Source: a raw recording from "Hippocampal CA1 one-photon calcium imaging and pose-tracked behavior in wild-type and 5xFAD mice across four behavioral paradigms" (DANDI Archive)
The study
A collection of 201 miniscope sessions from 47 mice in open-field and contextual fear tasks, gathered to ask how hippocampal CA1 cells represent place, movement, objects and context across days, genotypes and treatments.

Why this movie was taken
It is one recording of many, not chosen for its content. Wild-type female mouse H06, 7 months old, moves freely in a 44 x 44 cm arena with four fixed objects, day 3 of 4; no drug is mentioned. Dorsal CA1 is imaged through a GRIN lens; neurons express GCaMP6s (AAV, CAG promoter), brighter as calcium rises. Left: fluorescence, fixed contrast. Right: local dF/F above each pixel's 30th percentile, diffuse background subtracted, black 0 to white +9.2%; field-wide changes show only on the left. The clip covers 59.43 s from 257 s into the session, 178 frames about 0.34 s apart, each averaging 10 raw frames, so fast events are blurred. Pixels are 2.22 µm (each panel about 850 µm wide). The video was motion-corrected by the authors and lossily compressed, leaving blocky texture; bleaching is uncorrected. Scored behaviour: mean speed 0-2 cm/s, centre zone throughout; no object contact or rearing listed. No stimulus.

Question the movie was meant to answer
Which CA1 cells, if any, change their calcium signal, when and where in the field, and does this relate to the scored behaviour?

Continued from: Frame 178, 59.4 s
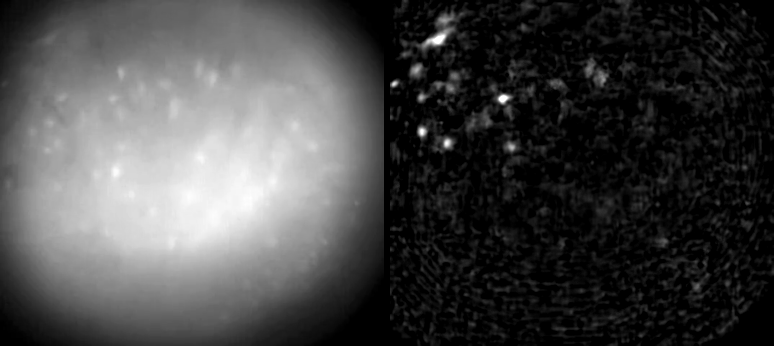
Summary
CA1 pyramidal neurons encode place and context by sparse firing. Spikes admit calcium, GCaMP6s brightens, and the signal decays, here over roughly 1.5-5 s in most cells. With the mouse nearly still, a few cells at a time were active and membership kept changing. One left-margin neuron led at 0.0 s. Three separated cells rose at 4.4-4.7 s with fainter ones, opening the busiest stretch (5-9 s), and staggered successors followed to 15.4 s. Another strong group formed at 20.8-21.8 s, then cleared calcium over several seconds.

Two upper-centre neurons, about 85 µm apart, had long signals. The first was elevated from 4.4 to about 15 s. The second rose in steps at about 16, 21 and 31 s and declined slowly after each, until about 46 s. Left-side cells recurred at 36-43 s, scattered cells followed to 56 s, and activity nearly stopped at 57.1 s. Five cells then rose by 58.4 s and more joined by 59.4 s. Shared excitation could produce such groups. The broad glow also jumped, by up to 10%, without blurring somata or shifting tissue by more than about a micrometre, so neuropil calcium is a likelier cause than movement of focus.

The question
This movie answers the question partly. Which cells, when and where is fairly clear: compact somata, mainly in the upper and left field, change calcium, as at 0.0, 4.7, 11.8, 21.8, 39.6, 42.3 and 58.4-59.4 s. Much of the centre and lower field stays quiet. Lower-right sources (28.2, 51.0 s) are less certain: some dip when the glow jumps, but over the whole clip they hardly follow it, and some rise fast and decay slowly like transients. Cell identities are approximate without segmentation.

The relation to behaviour is only hinted at. Speed stays at 0-2 cm/s in the centre zone, with no object contact or rearing. The six 2-s bins at 2 cm/s have a slightly brighter field than those at 1 cm/s (about 4%) and more active area, but the rank correlations are weak (about 0.3) and speeds are rounded. In two comparison recordings with more movement, one from this mouse on day 1, the broad glow follows speed strongly (rank correlation about 0.8). Small movements may therefore drive part of the glow. Activity clearly does not require running, and a place contribution cannot be excluded.

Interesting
1. The second upper-centre neuron decays with a time constant near 11 s after its two larger rises, far slower than most other cells. Three bursts cleared slowly fit this better than continuous firing; strong calcium buffering, high GCaMP expression or an interneuron could be why. The slow decay is fairly certain, its cause is not. Measure its decay across the session, and identify its type with a pyramidal-specific promoter or later histology.

2. Cells recur in different company. The opening left-margin site is active again near 12, 21, 39, 54 and 58-59 s, and the brightest cell at 58.4 s is the leader of 11-13 s. This could reflect flexible ensembles replayed at rest, or place cells that keep coding location during immobility as arousal fluctuates (PMC13400744). I am fairly sure of the recurrence and unsure of replay. Segment the cells, test coactivity against shuffled data, and record ripples simultaneously.

3. Some bright somata, notably one in the left-central field, never show a strong dF/F signal in the clip. High expression, tonic firing or unhealthy cells could explain this; absence of large transients is clear, its cause unknown. Check whole-session traces and nuclear GCaMP filling in histology.

